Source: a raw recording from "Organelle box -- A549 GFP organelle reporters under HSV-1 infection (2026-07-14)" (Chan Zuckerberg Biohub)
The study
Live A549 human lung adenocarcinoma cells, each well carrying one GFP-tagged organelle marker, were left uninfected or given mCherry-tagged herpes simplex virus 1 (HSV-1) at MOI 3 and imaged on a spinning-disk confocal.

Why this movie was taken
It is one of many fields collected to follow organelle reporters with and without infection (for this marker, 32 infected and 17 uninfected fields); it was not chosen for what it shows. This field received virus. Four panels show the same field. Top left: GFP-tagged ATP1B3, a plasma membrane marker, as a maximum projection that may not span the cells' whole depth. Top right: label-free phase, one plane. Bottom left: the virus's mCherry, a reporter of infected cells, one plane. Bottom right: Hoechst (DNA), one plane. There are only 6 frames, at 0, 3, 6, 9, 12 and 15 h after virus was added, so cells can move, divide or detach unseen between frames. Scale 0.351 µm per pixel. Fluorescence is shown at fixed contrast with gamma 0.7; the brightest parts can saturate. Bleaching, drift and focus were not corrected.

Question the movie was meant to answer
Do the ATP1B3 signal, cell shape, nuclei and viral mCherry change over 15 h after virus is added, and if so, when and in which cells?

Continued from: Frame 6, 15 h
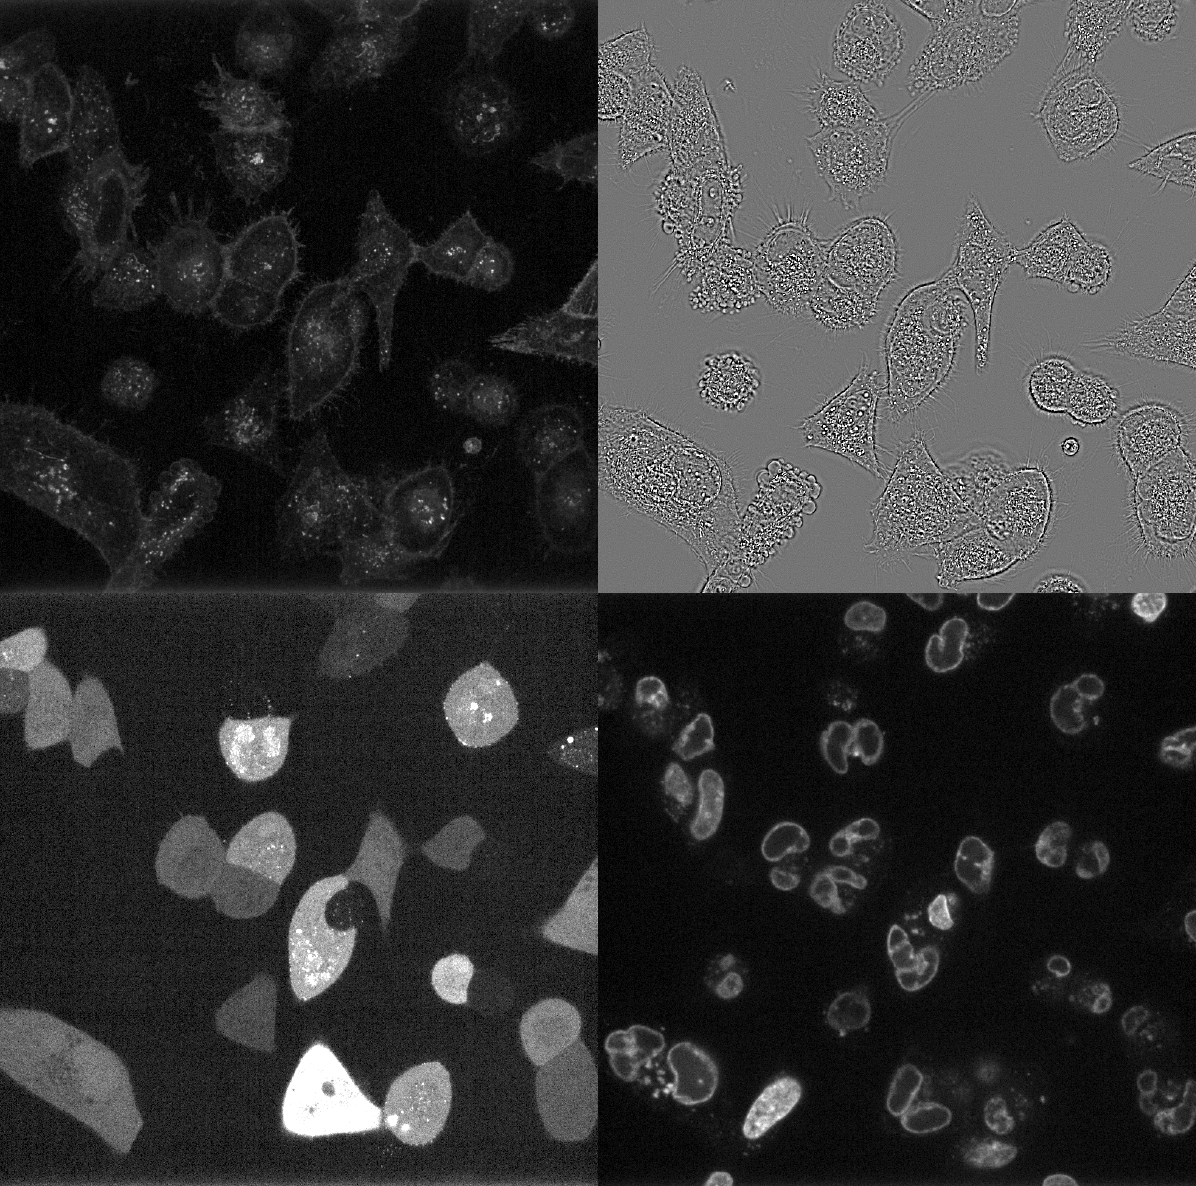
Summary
A549 cells grow as adherent islands, and ATP1B3, the sodium pump's β3 subunit, occupies their surface, contacts and internal dots. HSV-1 must deliver its genome to the nucleus before it can express genes there. At 0–3 h no cell shows viral mCherry, yet several cells retract and contacts loosen. At 6 h one cell is clearly positive and two are faint; at 9 h a few are bright and others faint; by 12 h about two-thirds express mCherry, and by 15 h most do. Cells infected at MOI 5 in other work differed by more than 3 h in onset [PMC5671993], so this stagger probably reflects unequal entry and gene expression, perhaps with some later spread. Many nuclei acquire thin DNA rims around dim interiors, consistent with replication compartments pushing chromatin outward [PMC6832731]. Islands break into narrower or rounder cells, but even the brightest cell stays attached and spread. The ATP1B3 signal of the typical cell falls by about three-quarters, leaving internal dots relatively prominent.

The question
Largely answered at the level of the culture. Viral mCherry is absent at 0–3 h, sparse at 6–9 h and widespread at 12–15 h. ATP1B3 dims slightly at 3 h, by about 40% at 6 h and 77% at 15 h; three uninfected fields lose only about 20% by 15 h, and two other infected fields dim as this one does. Bleaching therefore cannot explain most of it. Reduced synthesis after host shutoff, or removal from the surface, could. Cell cover falls from 82% to 65% while uninfected fields become confluent, so retraction also accompanies virus exposure. By 15 h about 40% of measurable nuclei have rims brighter than their centres, against 0–6% in uninfected fields. Nuclear number does not rise here, but grows by about 40–50% in uninfected fields. Which cell changes when is less certain: ATP1B3 loss and retraction include reporter-negative cells, which may be infected below detection or responding to neighbours. Blebbing is present at 0 h and strongest in reporter-negative cells, so it is not a clear infection marker.

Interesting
1. Nuclear hollowing can precede detectable mCherry. The triangular cell has a rimmed nucleus while negative at 12 h and is positive at 15 h; the top-right cell shows a milder rim at 3 h and faint mCherry at 6 h. Replication might begin before enough reporter accumulates. Confidence is moderate; stain ICP8 and viral DNA.

2. mCherry distribution differs between cells. The upper and central positive cells develop foci overlapping nuclei, whereas the brightest cell is diffuse already at 9 h, so foci do not simply follow expression level. They could be replication or capsid assembly sites, or protein aggregates. The difference is clear, its meaning uncertain; identify the tagged protein and co-stain ICP8 and capsid.

3. The central cell forms a mCherry-free pocket around condensed DNA at 12–15 h. It may be wrapping a dying neighbour, which could affect clearance or transfer of virus. Confidence is moderate for wrapping, low for engulfment; use faster three-dimensional imaging with membrane and caspase markers.

